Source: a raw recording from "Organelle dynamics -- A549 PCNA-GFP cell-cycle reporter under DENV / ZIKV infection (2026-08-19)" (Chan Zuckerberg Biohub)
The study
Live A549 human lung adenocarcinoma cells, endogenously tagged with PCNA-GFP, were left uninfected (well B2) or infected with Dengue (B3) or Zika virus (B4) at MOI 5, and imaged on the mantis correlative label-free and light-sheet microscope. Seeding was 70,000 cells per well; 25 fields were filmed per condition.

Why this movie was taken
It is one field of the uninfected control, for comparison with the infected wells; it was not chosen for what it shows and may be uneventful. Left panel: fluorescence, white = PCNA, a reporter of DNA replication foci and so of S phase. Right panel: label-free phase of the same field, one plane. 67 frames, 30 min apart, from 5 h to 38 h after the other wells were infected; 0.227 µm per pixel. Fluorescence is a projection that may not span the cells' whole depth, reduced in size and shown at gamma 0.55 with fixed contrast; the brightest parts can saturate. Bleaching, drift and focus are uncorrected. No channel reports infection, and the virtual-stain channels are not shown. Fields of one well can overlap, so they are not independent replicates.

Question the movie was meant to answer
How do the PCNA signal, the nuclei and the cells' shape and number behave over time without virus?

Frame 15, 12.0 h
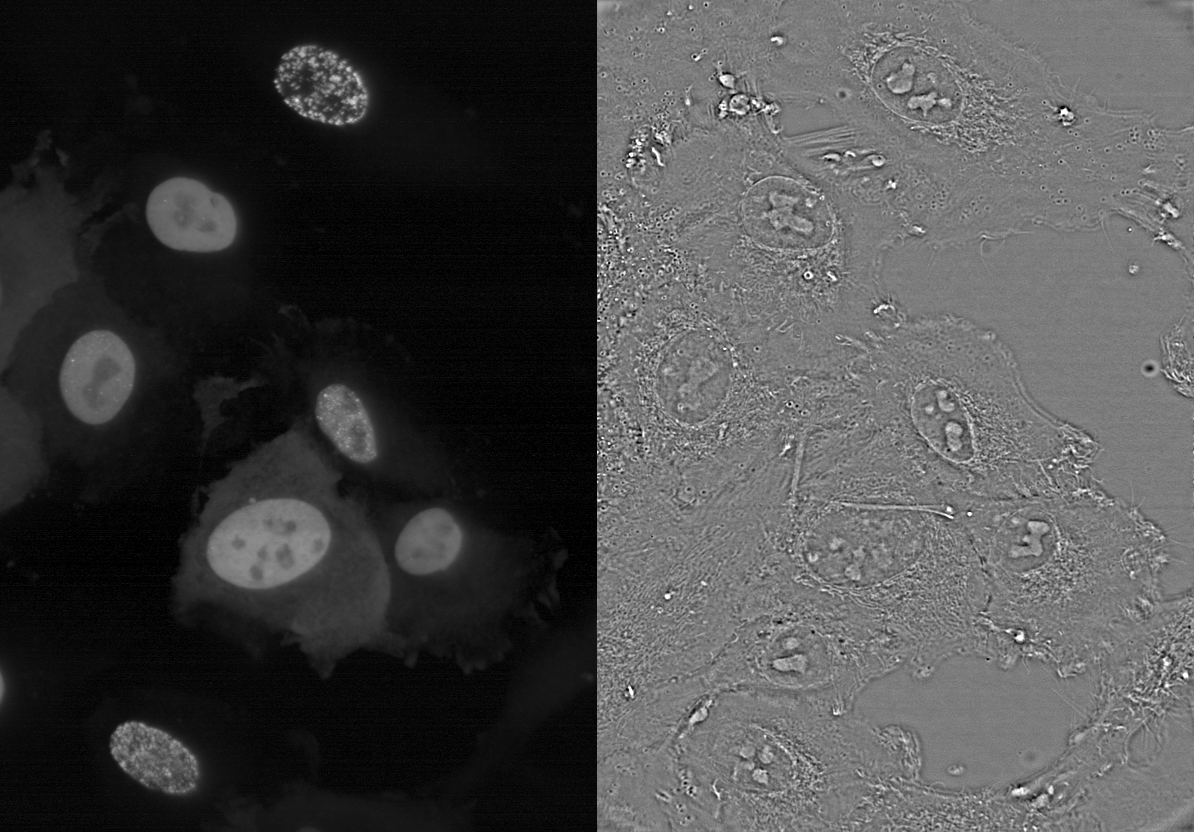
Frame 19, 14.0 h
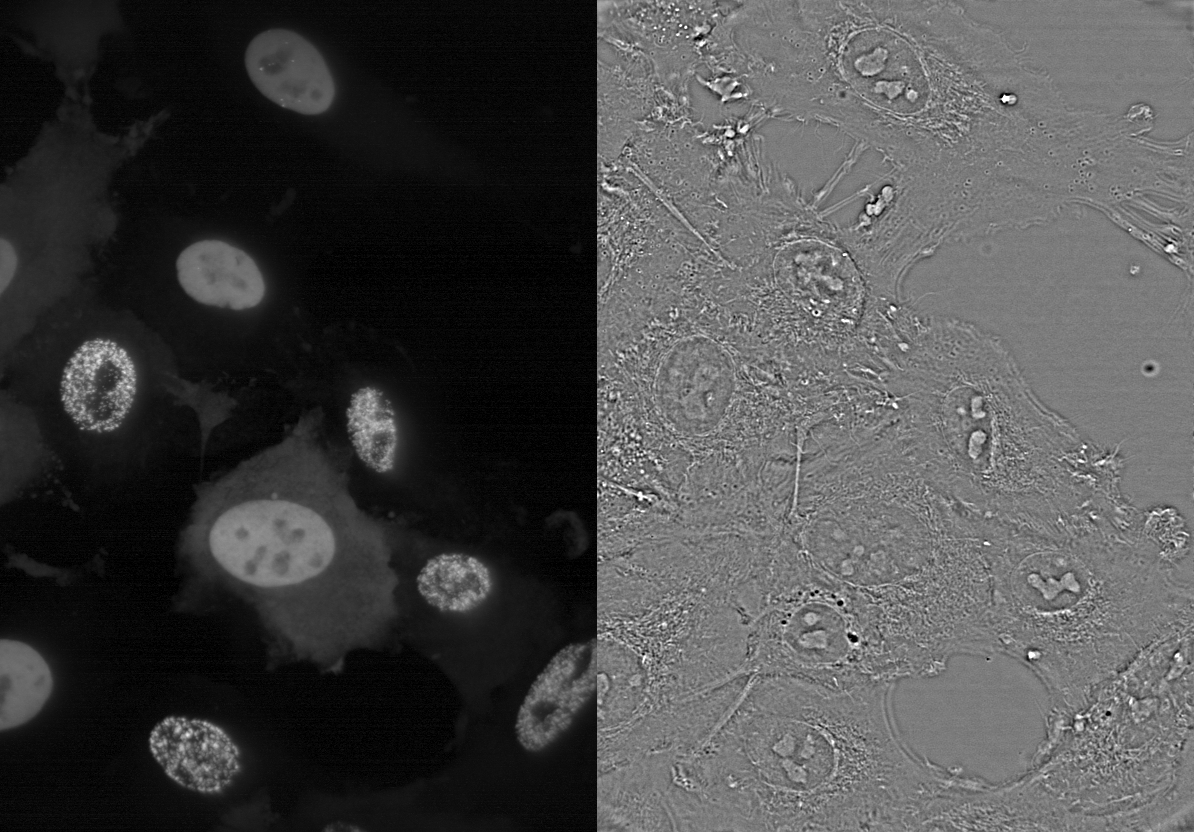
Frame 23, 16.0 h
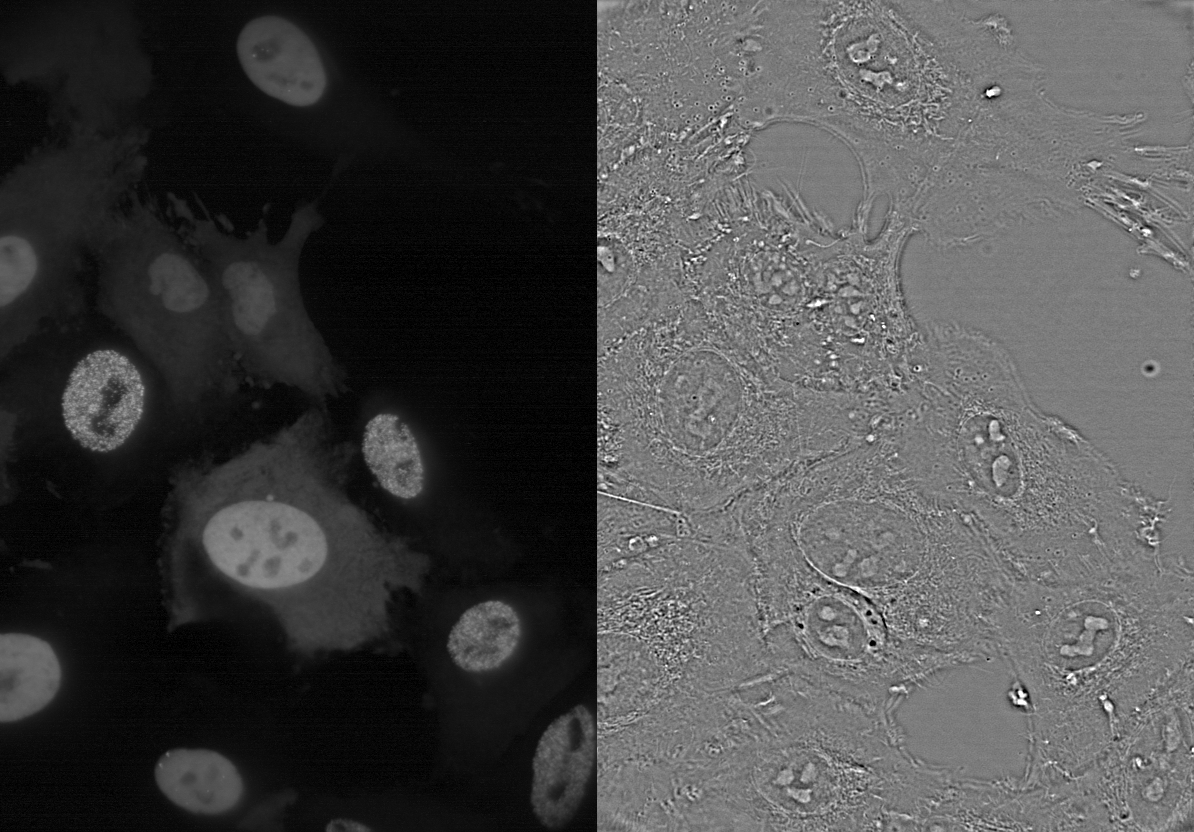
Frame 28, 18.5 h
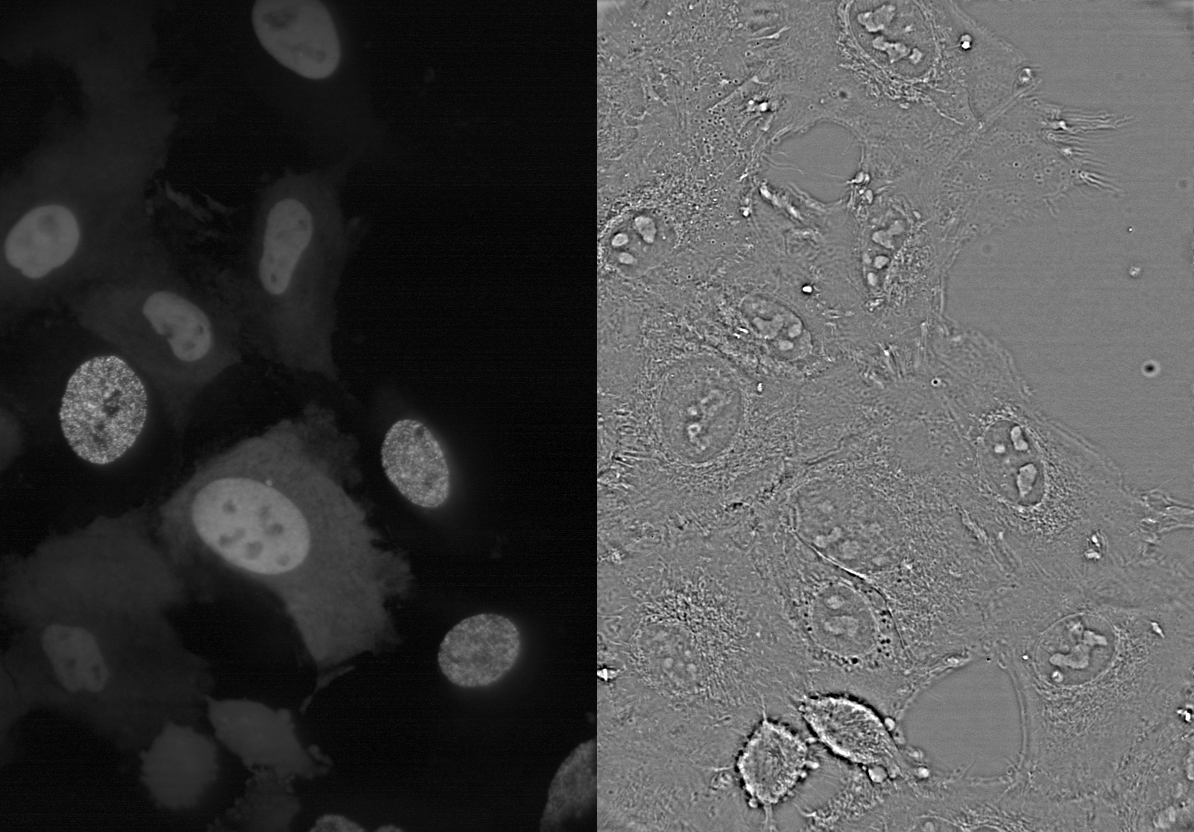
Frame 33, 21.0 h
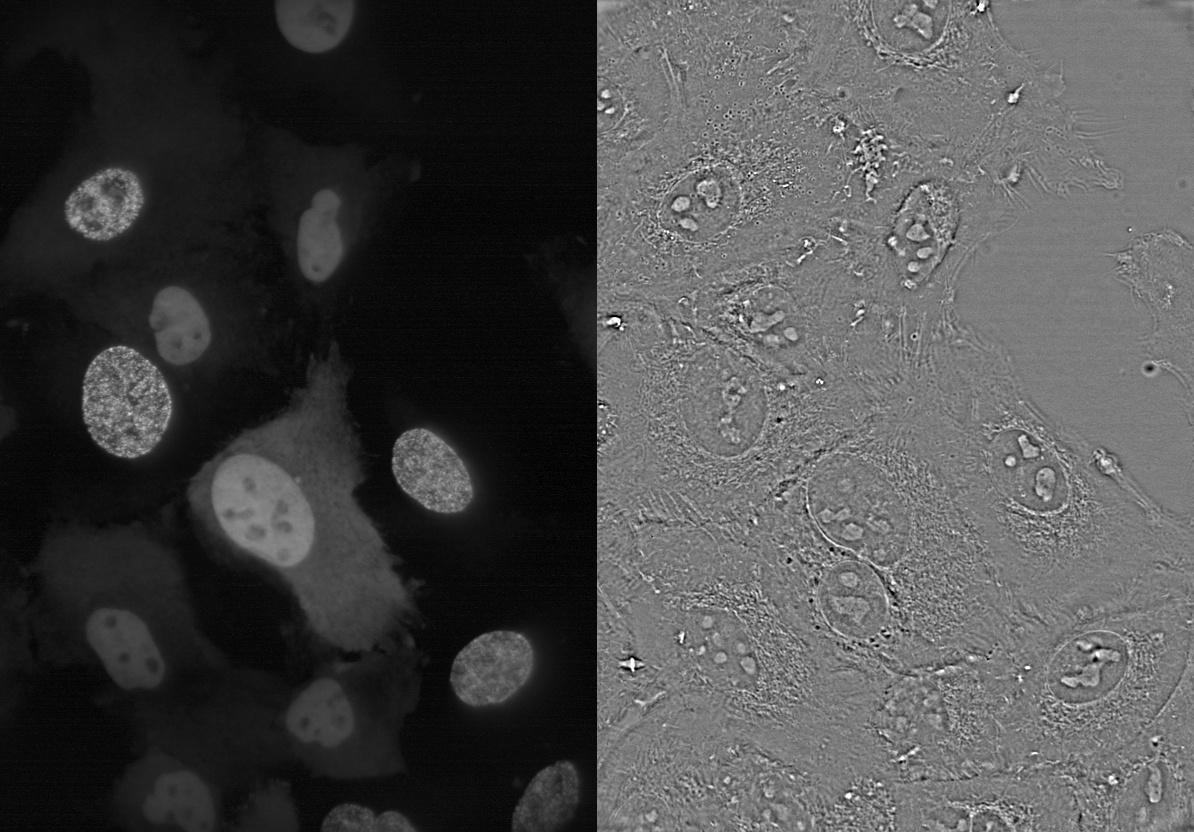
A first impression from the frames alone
A roughly 20 h S phase leaves PCNA specks that persist for at least 5 h. Seen: replication foci appear at 12-12.5 h, become very bright clusters by 31 h and unload by about 32.5 h. Scattered small specks then remain on diffuse PCNA through 38 h, with no mitosis. The other completed S phases lasted about 14-16.5 h. Inference: the specks may be post-replicative repair, stalled or under-replicated sites, or clamps not unloaded. They follow an unusually long S phase, which suggests replication stress without virus. Since DNA viruses and RNA viruses can both provoke damage responses, such a baseline matters for reading the infected wells.

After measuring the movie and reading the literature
Fixed PCNA specks remain after long DNA replication
In one of 32 uninfected lung cancer cells followed out of DNA replication, a cell with an unusually large nucleus that took about 20 hours to replicate, about fourteen pinpoint dots of the replication protein PCNA stayed in place for at least five and a half hours, while the other 31 kept none to about three.

What is untested comes first: no marker of DNA synthesis, damage or DNA content exists here, so the cause of these specks cannot be settled.

The observation itself holds, in one cell. In the left-middle nucleus, replication foci appear at 12.0 h, grow into bright late-S clusters, and give way to diffuse PCNA at 32.5 h, an S phase of 20-20.5 h. About fourteen clear specks then remain to the end at 38 h. After aligning the nucleus, sites are re-found in 51-84% of cases against about 20% by chance, and most bright ones keep their contrast, though some fade.

It is rare. Of 32 tracked control S exits, this cell has a median of 14 strong specks at 1.5-4 h after S; the other 31 have 0-2.5. Neighbours in the same frames have few. Control fields may overlap, so 32 is an upper bound on independent cells. The projection may miss part of the depth, which can hide specks but not make spots that turn with one nucleus for hours.

The proposed link to slow replication is weak. The other 12 control S phases with a seen start lasted 12.5-18 h, a wider range than the first reader gave. The 18 h cell has the second highest count, but cells at 16-16.5 h have 0-1. Without this cell, rank correlation is 0.75 (p 0.005) at a 20% cut, 0.30 (p 0.34) at 15% and 0.51 (p 0.09) at 10%.

The first reader missed that this nucleus was already as large before S as others are after it, and ended with the highest integrated PCNA. It may be tetraploid or re-replicating from G2. Size alone is not enough, as three other large post-S nuclei were nearly clean.

Best reading (inference): PCNA still bound at fixed sites left from the end of S phase. Idle clamps, slow forks and repair sites remain open, and replication stress is possible but not shown. Lack of mitosis for 5.5 h adds nothing, since other nuclei wait 8-10 h.

The record does not report this. Nearest in print, ATAD5 loss delays S phase and leaves replication factories in G2 (stated in PMC7229844). Benign G2/M DNA synthesis in unperturbed cultures is also known (PMC7900609). Live PCNA work scores G2 from the last focus to go (PMC3447815). What is left as new is a spontaneous, lasting, fixed set of specks in one unmanipulated human cell. Counting specks against S length and nuclear size in all 25 control fields is the next step.

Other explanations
Probabilities overlap, since several can be true together.
1. Tail of ordinary S/G2 exit, no damage (about 40%). For: many nuclei have 1-4 strong specks for 0.5-2 h, and main #0 and other4 #5 for 3-5 h. Against: 14 against at most 2.5 in the other 31, a gap rather than a smooth tail.
2. Size or ploidy alone (about 15%). For: pre-S nucleus as large as other G2 nuclei. Against: three other large post-S nuclei had 0-0.5 specks at the 20% cut (other2 #11, other3 #2, other3 #0). Their S lengths are unknown.
3. Re-replication from G2, or S phase of an already tetraploid cell (about 35% together). For: G2-sized nucleus for at least 7 h with no mitosis before S, then 1.5-fold growth and the highest integrated PCNA. Untested: DNA content.
4. A few slow forks, S phase not finished (about 25%). For: fixed foci. Against: brightness mostly flat, while late-S clusters change within 0.5-1 h.
5. Telomeric or other nuclear-body PCNA (about 7%): not testable.
6. Artefact (under 3%). The projection may not span the cell's depth, so counts are minimal and neighbours could hide specks outside it. It could not make spots that move and turn with one nucleus for 11-12 frames, nor could gamma, compression or fixed pixels. No frame averaging was used for the counts.

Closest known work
Nearest, opened in passages: PMC7229844. Its introduction states that ATAD5-depleted mammalian cells have delayed S phase and replication factories that persist into G2. Same: long S, then PCNA-type foci. Left as new: spontaneous, in one unmanipulated cell, as discrete fixed specks over a diffuse pool, followed live.
PMC3447815 (opened in passages): live endogenous PCNA in HeLa; S averages 7.2 h, G2 is scored from 'resolution of the last remaining focus' (129 min), foci do not move. Passages read report no long-lasting residual specks.
PMC7900609 (opened in passages): frequent G2/M DNA synthesis in unperturbed cultures, not linked to damage. A benign alternative; not live PCNA specks.
PMC11876327 (opened in passages): endogenous mRuby-PCNA in A549, replication stress and p21 quiescence. Passages read do not mention residual specks.
PMC5464964 (opened in passages): endogenous PCNA reporter; treats foci as absent in G2.
PMC6546911 (opened in passages): ATAD5 unloads PCNA; needed for normal S phase.
PMC4956615 (abstract only): PCNA kept on DNA into G2/M in yeast lacking Elg1.
PMC6436092 (abstract only): endogenous replication stress in unperturbed S phase.

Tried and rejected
A general link of specks to S length: depends on the cut. Tracks break in late S and near edges; this cell's track broke at frame 52 and was rejoined by eye. Other2 #16 gave 3-9 peaks at the 10% cut but 0 at 20% and none by eye, so not a case. Other2 #2 shows 26 and 22 peaks in two isolated frames and other7 #21 shows 15 in its last frame; these were not inspected further, are not persistent, and may be segmentation of a neighbour. Zika #25 is bright debris. Folder other6 was in /data although I did not open it; my loop processed it and its results are left out because its identity is not documented. All ten literature searches used.

